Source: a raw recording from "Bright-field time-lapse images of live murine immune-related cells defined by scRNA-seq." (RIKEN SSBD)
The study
Single live mouse cells were filmed in bright field, then isolated by an automated cell picker and typed by single-cell RNA sequencing. One set covers three cell lines (T cell, leukemia, hematopoietic progenitor), apparently imaged as a mixture (inferred from the file name); the other covers primary blood CD4+ T, CD8+ T and B cells.

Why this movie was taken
It is one of many recordings collected to pair a cell's images with its sequencing-defined type; it was not chosen for a particular event. This cell was typed as the hematopoietic progenitor line. Nikon Ti2-E inverted microscope, 20x objective, one focal plane, no fluorescent marker: grey levels are optical contrast and depend on focus. 30 frames, 1 min apart, 0 to 29 min. No treatment, stimulus or control is recorded; medium, temperature and substrate are unknown. The field is a 32 x 32 µm crop, apparently re-centred on the cell in each frame (inferred), so travel across the dish cannot be read. Frames were enlarged 4x from 100 x 100 px (0.08 µm per pixel as shown), with fixed contrast and no averaging.

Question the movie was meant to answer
No specific question is recorded for this movie; for description, do the cell's outline, size and internal texture change or stay the same over 29 min, and if they change, when and where?

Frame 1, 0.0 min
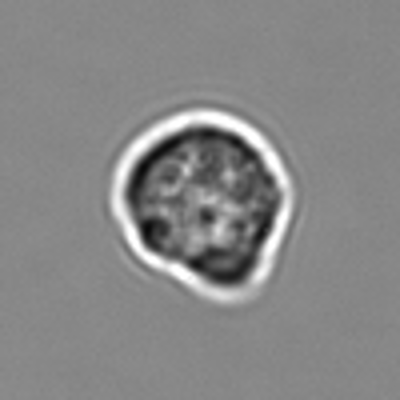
This is a single mouse hematopoietic progenitor cell, identified afterwards by its transcriptome. Cells of this kind generally grow in suspension, with a large nucleus, relatively little cytoplasm, and a thin actin-myosin cortex beneath the membrane. Cortical tension tends to round the cell. Where the cortex weakens or detaches, pressure can push out a bleb, while local actin assembly can instead extend a protrusion. With no stimulus recorded, the film probes spontaneous behaviour: whether shape, size and internal organisation hold over 29 minutes.

The cell now looks intact but polarised rather than spherical. Its body is roughly 12-14 µm across, and one side extends into a broad, blunt lobe, set off by a shallow indentation in the neighbouring margin. The lobe's interior is smoother and darker than the rest, as expected if cytoplasm fills it and larger organelles are excluded, though bright field cannot prove this. It could be a bleb, a protrusion or a trailing uropod-like end; one frame cannot tell these apart. The sharp, continuous boundary gives no sign of rupture. The granular interior, with a small ring-like body and several dark spots, probably combines vesicles, mitochondria and nuclear texture, but no nuclear border can be traced confidently.

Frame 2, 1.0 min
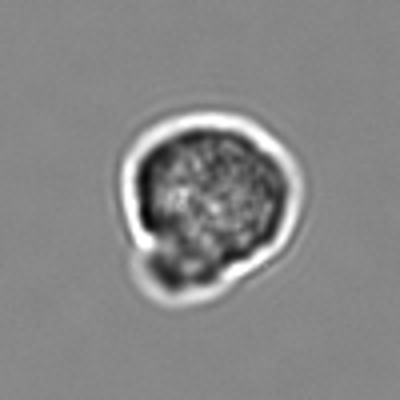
The cell remodels its surface within a minute. The broad blunt lobe is no longer where it was, and a more sharply necked lobe, about 6-7 µm wide, now projects from the neighbouring stretch of margin, where the indentation had been. The rest of the body has become rounder, with little change in overall size, so the cell is probably redistributing cytoplasm rather than swelling.

One explanation is that the cortex contracted at the old site while pressure pushed cytoplasm out through a weaker neighbouring region. In other cells, blebs form and retract within about a minute or two. The same lobe could instead have travelled along the margin, or the loosely held cell could have rolled; one-minute sampling cannot separate these. The ring-like body and dark spots can no longer be followed and the interior looks more finely granular, which fits rolling, organelle mixing or a focus shift. The lobe contains some granular material, so it is not purely clear cytoplasm.

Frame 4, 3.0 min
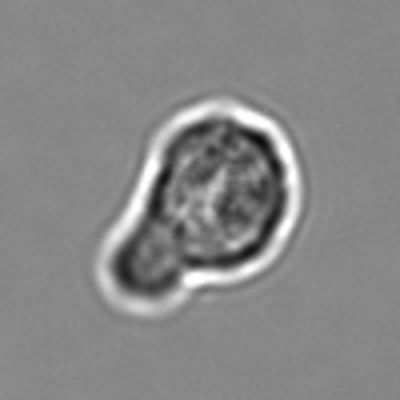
The cell is concentrating its protrusion at one pole. Rather than retracting within a minute or two, the lobe narrows by 2 min to a tapered stub that reaches farther from the body, then fills into a rounded lobe about 5-6 µm wide by 3 min. As it fills, the main body stretches toward it and its narrowest width falls slightly, from about 11 to 10.5 µm. This fits redistribution: a 5 µm lobe holds roughly a tenth of the body's volume, so supplying it should narrow the body by less than half a micrometre. The cell's projected area rises by about 8%, as expected when one rounded mass becomes two, although slight swelling or tilt cannot be excluded.

Cortical contraction in the body probably drives fluid cytoplasm into a weaker pole, either in repeated blebs at the same site or as one lobe that is squeezed and refilled. Its persistence on this flank weakens the idea that lobes hop around the margin, though rolling remains possible. A uropod-like pole is also possible, but without the cell's travel direction, front and rear cannot be assigned.

The lobe is now smoother, while coarse texture stays in the body, probably because the nucleus and larger organelles are held behind the neck.

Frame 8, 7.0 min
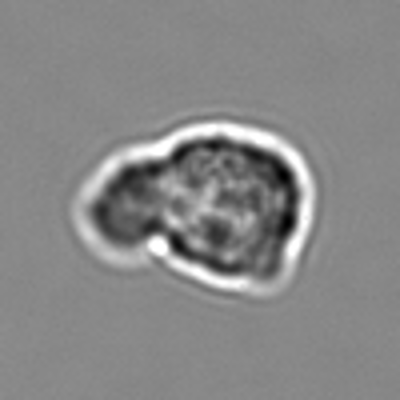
The cell holds one protrusive pole for several minutes, then abruptly reopens it. From 3 to 6 min the body rounds up while the lobe becomes a compact knob about 5 µm wide, on a neck that tightens to roughly 2-3 µm. By 7 min the neck has widened to 5-6 µm, the lobe has broadened, and the body has become angular, with a small blunt corner on its far side, about 120° around the margin from the lobe rather than directly opposite.

A contractile actomyosin band probably maintained the neck, then relaxed or was overtaken by flow, letting cytoplasm move through it again. This reopening argues against fragment shedding or cytokinesis. The lobe's persistence fits a stable uropod-like pole better than a single short-lived bleb, though repeated refilling between frames cannot be excluded. The lobe's bearing has shifted by about 30°, which could mean rolling, turning or sliding of the lobe.

Coarse texture stays mostly in the body, but grainy material now reaches the wider neck, as if organelles could enter again. The far corner may be a second weak or protrusive cortical site.

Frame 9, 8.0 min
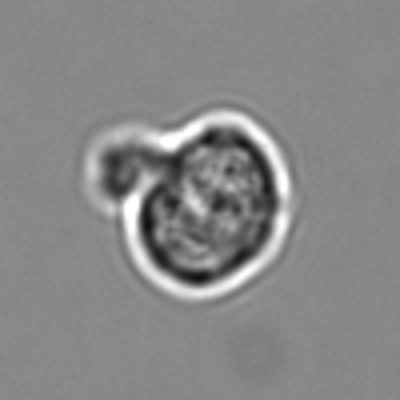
The cell draws in much of its lobe and closes the neck again, so the reopening at 7 min was brief. Within a minute the lobe shrinks from about 6 to 4 µm across, and its stalk narrows to about 2 µm. The body loses its far corner and becomes a smooth oval of about 11 by 13 µm, but its projected area does not grow. The lobe's contents probably flowed back: that amount would widen the body by less than half a micrometre, and its narrowest width does rise slightly. The frames do not prove the return.

Renewed actomyosin contraction in the lobe and neck probably drove this retraction. The far corner was a transient site rather than a lasting second pole. Coarse granules are again confined to the body, as if the neck excludes them.

The lobe now hooks back alongside the body, so it is flexible at its base. Its weaker edge contrast suggests that it is thinner or tilted out of focus, which could exaggerate the shrinkage. The continuous stalk still shows no shedding.

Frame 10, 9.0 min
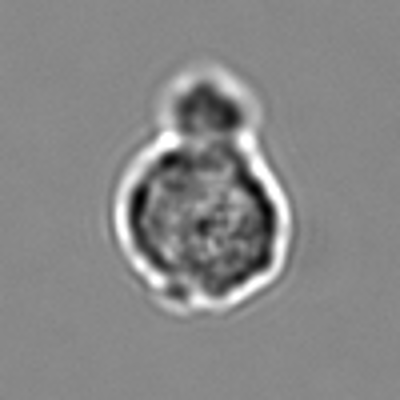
The cell reopens its neck and broadens the lobe again, so the closure at 8 min was brief. The lobe now stands straight out from the body, about 5 µm across, on a base widened from roughly 2 to 4-5 µm. Relaxed contraction at the neck probably let cytoplasm back in. However, the body has not clearly shrunk, so part of the change may be the lobe turning into a different view. Its bearing has swung by about 70°, which fits rolling or pivoting at the base, though a new lobe beside a retracted one is possible.

Nearly opposite the lobe, the cell pushes out a small bump about 2 µm wide, with smooth contents and a faint edge. It resembles a small bleb where cortex has weakened. The corner at 7 min lay about 40° away from this position when both are measured from the lobe, so the far side of the cell yields repeatedly, but not necessarily at one site.

Coarse granules remain in the body. The lobe's soft outline still suggests that it is thinner or out of focus.

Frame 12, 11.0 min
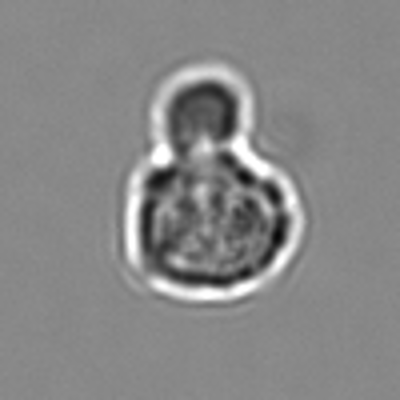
The cell refills its lobe while the body shortens toward it. At 10 min the lobe is still small, about 3.5 µm long. By 11 min it has lengthened to about 5.5 µm and rounded up, while the body has shortened along the lobe axis from about 12 to 11 µm and widened from about 11 to 12 µm across it. Contraction of the body along this axis probably drove cytoplasm through the neck, which opens from about 3 to 4-5 µm. The body's projected area falls only slightly, so most of its change is one of shape; the lobe needs little volume from so large a body, and tilting could contribute.

The lobe is again smooth inside while the granular texture stays in the body, so fluid cytoplasm probably moved ahead of larger organelles. Its outline is crisper, as expected of a fuller lobe or one turned into focus.

The small bump on the far side is gone by 10 min, a lifetime of under two minutes that fits a bleb resealed by new cortex. The lobe, by contrast, keeps its bearing and is reinflated, supporting a persistent weak or uropod-like pole.

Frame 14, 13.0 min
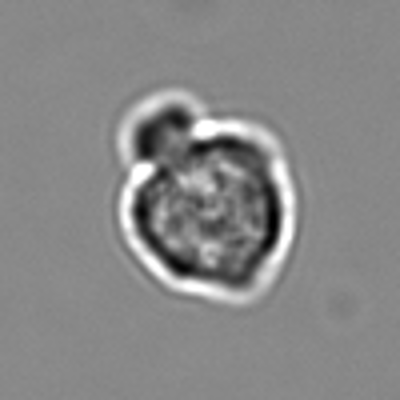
The cell draws its lobe back in and rounds up, then begins to yield again at the opposite pole. By 12 min the lobe has shortened from about 5.5 to 4 µm while the body becomes nearly circular, about 11-12 µm across, as expected if cortical tension returns cytoplasm to the body. A sharp margin then runs across the lobe's base. It may be a tightened cortex or an overlapping edge, but it is not a lasting partition: by 13 min the lobe, now a stubby cap about 3.5 µm long, is again continuous with the body through a base about 4 µm wide.

The body then loses its roundness and pushes out a blunt, smooth-filled corner almost directly opposite the lobe. The bump at 9 min was also nearly opposite, while the corner at 7 min was well off that axis. Together they suggest a two-ended axis with weaker cortex at both poles, though not a single fixed far site. The axis has turned by about 30° since 11 min, perhaps through rolling.

At 12 min a pale cleft crosses the interior, possibly a nuclear fold. It is not recognisable at 13 min, so rotation or focus may explain it.

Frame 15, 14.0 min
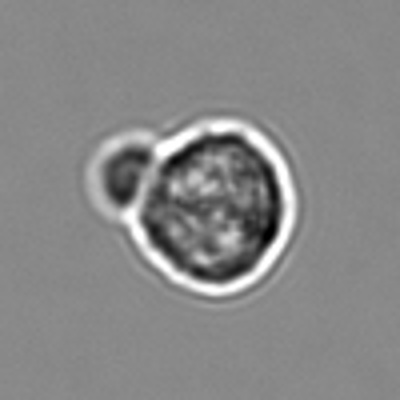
The cell pulls in its far corner and rounds up again, so that yielding lasted less than two minutes, like the ones before it. The body is now nearly circular, about 11-12 µm across, as expected if cortical tension recovered and flattened the weak site. The cell's projected area falls by about 7% while the lobe keeps its size, which fits a body that thickens out of plane as it rounds; volume itself cannot be read from one focal plane.

The lobe persists as a smooth cap about 4 µm deep and 5 µm wide, but a thin, continuous margin again separates it from the body. This repeats the 12 min appearance, so the cell alternates between an open and an apparently closed base. Actomyosin may be rebuilding a cortex across it, or the lobe may have tilted so that the body's edge overlaps an open neck. The line is fainter than the outer edge, so complete separation is not shown.

The lobe's bearing has turned by about 40° and the pale patches in the body are rearranged, which fits rolling, although a lobe sliding along the margin remains possible.

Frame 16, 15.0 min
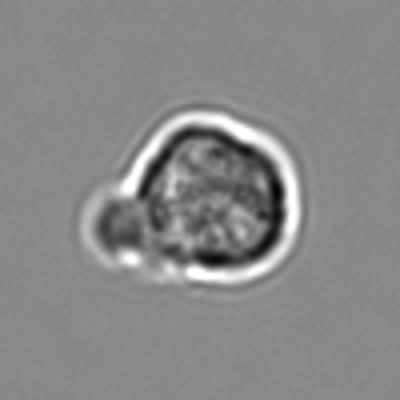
The cell reopens the lobe's base and spreads the junction along one flank. The margin that crossed the base at 14 min is no longer continuous, so it was not a lasting partition, as at 12 min. The lobe stays about 5 µm across, but its connection to the body now spans roughly 6-7 µm, and on one side the sharp edge breaks into pale patches and faint grey material. This stretch may be wrinkled membrane, small blebs or thin cytoplasm where the cortex is being rebuilt. Tilt out of focus could also break up the edge, so rupture is not shown, and the body has not visibly shrunk.

The body also loses its roundness within the minute, forming a broad shoulder beside a shallow indentation away from the lobe. Uneven cortical contraction probably caused this, so yielding is not confined to the two poles. The lobe's bearing has shifted by about 30° and the internal texture is finer, which again fits rolling or a changed focal level.

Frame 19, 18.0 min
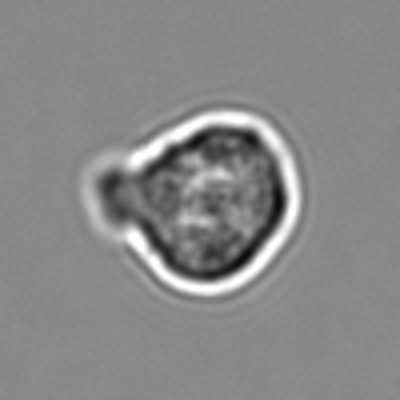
The cell restores its ragged flank, yields again at the far pole, then draws part of its lobe back into a tapering body. By 16 min a continuous, though faint, edge bounds the flank. With no loss of projected size, this fits a brief cortical disturbance or tilt rather than rupture. The body is then angular, with a blunt apex and a flattened side, as uneven cortical contraction would produce.

By 17 min the body rounds up beside a broad lobe about 6 µm wide, and a bump about 2 µm wide appears almost directly opposite it. It is gone a minute later. Its position matches the brief yieldings at 9 and 13 min, which strengthens the case for a recurrent weak pole.

By 18 min the lobe has narrowed to about 4 µm while the body has grown by about 6% in projected area and lengthened along their axis to about 12.5 µm, so cytoplasm probably flowed back. The apparent margin across the base at 16-17 min has gone, leaving smooth continuity through a base about 4 µm wide and again arguing against a lasting partition.

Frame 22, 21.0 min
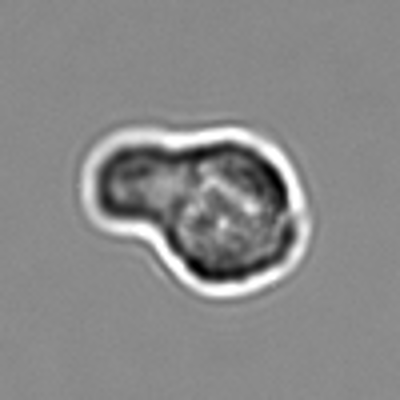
The cell pumps cytoplasm between body and lobe in a full cycle, then fills the lobe further. At 19 min the lobe swells to about 6 µm wide as the body narrows to roughly 10-11 µm along their axis. At 20 min the lobe shrinks and the body widens to nearly 13 µm, becoming angular. By 21 min the lobe is about 6 µm long and wide, on a base opened to about 5 µm, with the body back to about 10 µm. These opposite changes, at a nearly steady bearing, favour exchange through one persistent pole over rolling, probably driven by alternating contraction of body and lobe.

Coarse texture stays behind a rounded front at the base, possibly the nucleus, although the lobe now contains some structured material.

Away from the lobe, a pale line lies just inside the edge at 21 min, as if membrane had lifted from the cortex in a shallow bleb; a fold is also possible. A similar strip appeared on another flank at 19 min, so weak sites are not confined to the poles.

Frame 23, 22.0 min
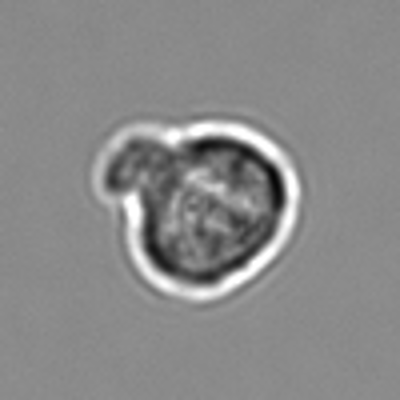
The cell draws part of its lobe back and refills its body, starting the emptying half of another exchange cycle. Within a minute the lobe shortens from roughly 5-6 to 4 µm and bends alongside the body, while the body widens along their axis from about 10 to 11 µm and rounds up. Renewed contraction in the lobe probably returned cytoplasm through a base that stays open at about 5 µm, unlike the tight stalk at 8 min. The lobe's softer edge suggests that it is also thinner or tilted, which could exaggerate the loss.

A pale oblique band in the body keeps a similar orientation, so a large roll is unlikely this time and the lobe probably flexed at its base. A pale arc still borders the coarse texture behind the lobe, consistent with a nuclear edge, though unproven.

The far flank is now flatter, and the pale line there has given way to fine oblique streaks. This fits a shallow bleb being retracted into wrinkled cortex, or a shifting fold.

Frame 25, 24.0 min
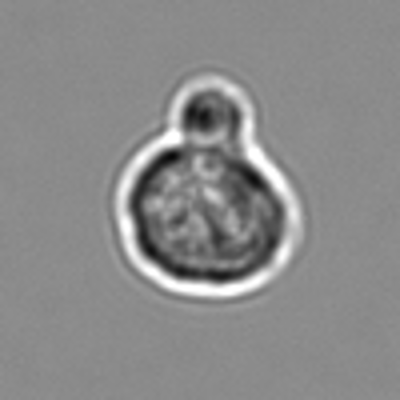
The cell keeps emptying its lobe for another minute, then refills it. At 23 min the lobe is a smooth, faint-edged cone, about a fifth smaller in projected area than at 22 min, with a dark margin across its base. The body has become polygonal, about 11-12 µm across and slightly wider at its narrowest, as returned cytoplasm and uneven cortical tension would produce. By 24 min the margin is interrupted, and the lobe is a crisp knob about 5 µm across on a base nearly as wide. The body has shortened along the lobe axis and widened to about 12 µm, so its contraction probably pushed cytoplasm outward, although the lobe turning into focus could exaggerate the filling.

The lobe now holds a dark inclusion, and a small ring-like body, possibly a vesicle or vacuole, sits just inside the neck. Organelles may therefore reach the open base, while most coarse texture stays in the body.

The lobe's bearing turns about 60° over two minutes. The interior pattern does not turn with it, so flexing, sliding of the lobe or a roll out of plane is at least as likely as the whole cell spinning in the plane of the dish. A blurred corner on the far flank at 23 min is only a faint edge a minute later.

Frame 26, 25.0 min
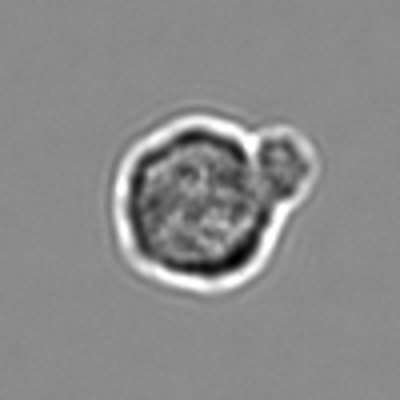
The cell draws its lobe partly in and rounds up, ending the filling seen at 24 min. The lobe shrinks from about 5 to 4-4.5 µm wide and becomes slightly angular, while the body goes from a broad oval to a nearly circular, faintly polygonal outline 11-12 µm across. Renewed, uneven cortical tension would do this. The body gains no projected area, but rounding thickens it out of plane, and so small a lobe would return too little cytoplasm to see; the softer-edged lobe may also simply have tilted.

The neck tightens asymmetrically: a sharp cleft cuts in on one side, while the other side runs smoothly into the flank. The base stays continuous across about 4 µm, with no sign of shedding.

The lobe's bearing swings by another 60°. The body's pale bands are rearranged but do not follow that turn, so simple rotation in the plane of the dish is not supported; a roll out of plane, a lobe shifting along the cortex or organelle mixing could explain both. The lobe's dark inclusion is gone, and a ring-like feature now lies deeper in the body, but neither can be traced reliably, so organelle return is unproven.

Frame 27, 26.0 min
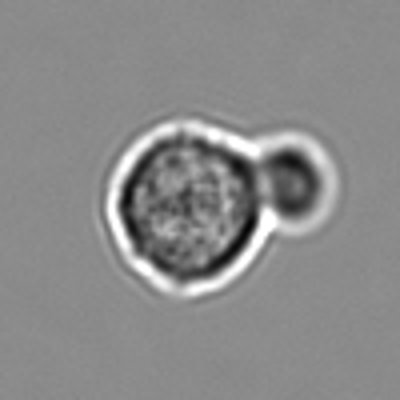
The cell rounds its lobe up again and sets it off behind a more even neck, so the partial retraction at 25 min was brief. The lobe changes from a small angular knob to a smooth dome, widening from about 4-4.5 to 5 µm, as expected if pressure overcomes cortical tension and refills it. The body narrows by about 0.4 µm and loses about 5% of its projected area at the same time, which fits the body as the source of the added cytoplasm. The lobe's broader, softer halo suggests a changed height or focus, which could exaggerate the filling.

The one-sided cleft has become a constriction on both flanks, about 4 µm across, with a pale band over the base. Actomyosin may be tightening there, but similar margins at 12, 14 and 23 min did not last.

The lobe's bearing shifts by only about 10°, yet fine granules replace the body's pale bands, perhaps through rolling about the lobe axis, organelle mixing or a focus change. Small creases notch the margin near the lobe and on the far flank, which fits uneven cortical tension.

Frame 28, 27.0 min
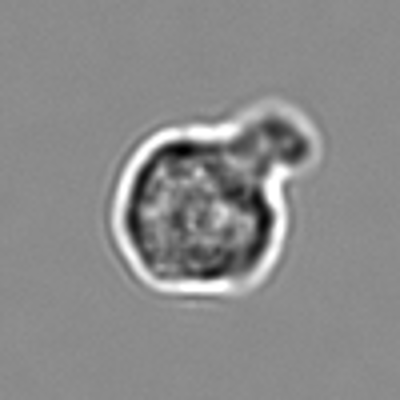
The cell reopens the base of its lobe and draws the lobe partly in, so the constriction at 26 min was another temporary narrowing. The lobe changes from a smooth dome about 5 µm wide to a smaller, angular, crumpled knob of about 4-4.5 µm, and grey, smooth-textured material now runs continuously into the body through a base about 4 µm wide. Contraction of the lobe cortex probably pushed cytoplasm back: the body regains about 5% in projected area, reversing its loss a minute earlier. The lobe's soft edge still allows for some tilt.

The body has also become polygonal, with a flattened side away from the lobe, as uneven cortical tension would produce. Beside that flat side the margin blurs at one corner, perhaps a weak site beginning to yield or an edge out of focus.

Mottled structure now appears in the lobe, which could be small organelles entering or folded membrane. Coarse texture still stops behind the base. The lobe's bearing shifts about 30°, but the body's rearranged interior does not follow that turn, so a change of focal level, a roll out of plane or organelle mixing are all possible.

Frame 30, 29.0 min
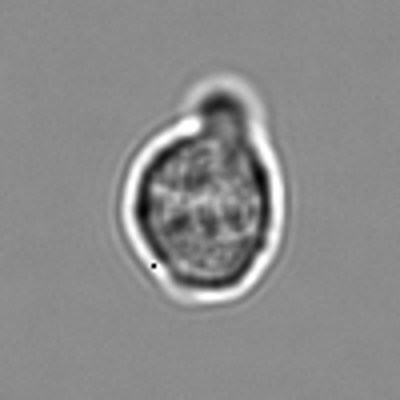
The cell completes one more exchange: it fills its lobe, yields at the opposite pole, then draws much of the lobe back. At 28 min the lobe is a smooth oval about 6.5 by 4.5 µm, with a margin across its base, and a blunt, smooth-filled corner projects directly opposite. Both ends give way together, as expected if body contraction raises pressure against two weaker cortical sites, though a flank edge between them also blurs. By 29 min the corner has flattened and the lobe has lost about half its projected area and is about 3.5 µm wide. Its base is open again, and the body has lengthened along their axis from roughly 12 to 13 µm and grown about 8% in projected area, so cytoplasm probably flowed back. Tilt may add to the change, since the bearing turned by about 27° in that minute.

Over 29 minutes, the cell's projected area stayed within about 10% of its mean while its outline changed almost every minute. The lobe, apparently one persistent pole, kept emptying and refilling without visible shedding or division. Internal texture kept rearranging without following the lobe's turns, so organelles cannot be tracked. This fits spontaneous cortical contractility; migration cannot be judged.

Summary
This hematopoietic progenitor behaves like a pressurised body inside a contractile shell. In other cells, actomyosin tension in the cortex rounds the cell and pushes cytoplasm out where the cortex is weak (PMC3989058); the same mechanism probably operates here, although no molecule was labelled.

The cell starts with a broad, blunt lobe (0 min), and by 3 min a narrower lobe projects from a rounded body. The lobe forms a necked knob, reopens at 7 min and shrinks onto a thin stalk at 8 min. It then repeatedly refills (11, 17, 19, 21, 24, 26, 28 min) and partly empties (12, 18, 20, 22-23, 25, 27, 29 min). The body tends to narrow as the lobe fills and to widen as it empties, most clearly at 18-21 min, when the lobe's bearing was nearly steady; this is the best evidence for cytoplasmic exchange. Brief corners or bumps appear on the far side (7, 9, 13, 17, 28 min), nearly opposite the lobe in all but the first. One flank looks ragged at 15 min but has a continuous edge by 16 min. The cell neither visibly divides nor sheds a fragment, and ends with a small lobe open to the body.

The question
The movie answers this partly. Outline clearly changes, almost every minute and mainly at the lobe and its neck, with briefer changes at the far side and flanks; 0, 8, 15, 24 and 29 min show the range. Overall size shows no sustained change: projected area stays between about 116 and 137 µm² with no trend, the body about 10-13 µm across, and the lobe between about 3 and 7 µm. Filling the lobe from 4 to 6 µm needs only about a tenth of the body's volume, so larger swings in body length are changes of shape. One focal plane cannot establish constant volume. The lobe often reverses from one frame to the next, so its true rhythm may be faster than the sampling. Internal texture rearranges throughout, with coarse granules mostly in the body and the lobe usually smoother. The pattern does not generally turn with the lobe, so rotation in the plane of the dish does not explain it, but rolling out of plane, focus and organelle movement cannot be separated. Cause and migration remain unanswered, without perturbation or dish coordinates.

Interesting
1. The lobe appears to persist while repeatedly filling and emptying, and its bearing wanders back and forth. Among three other recordings of this cell line, one cell carries a similar lobe throughout while two stay nearly round, so this looks like a state that some cells adopt. It could be a uropod-like pole, a site that blebs repeatedly, or a relative of the contractility-driven stable bleb of zebrafish progenitors (PMC4328143). Persistence is moderately certain; identity is not. Human progenitors concentrate moesin, CD43 and CD44 in the uropod (PMC2794375), so faster 3D imaging of these with membrane, F-actin and myosin could distinguish them, and myosin inhibition would test whether contraction drives the exchange.

2. The far side yields briefly several times, at 9, 13, 17 and 28 min within about 20° of directly opposite the lobe, and at 28 min it bulges while the lobe is full. Shared pressure acting on two weak poles could explain this. Confidence in the recurring position is moderate, but low for the mechanism, because other flanks also blur or bulge. Surface landmarks would show whether the site recurs, and local cortical ablation whether the poles are coupled.

3. The neck seems to hold back coarse contents, although a dark inclusion lies in the lobe at 24 min. Nuclear size or a cortical barrier could sort organelles. Confidence is moderate for the texture difference, which fades in some frames, and low for the mechanism. Nuclear and mitochondrial dyes with 3D tracking would test it.

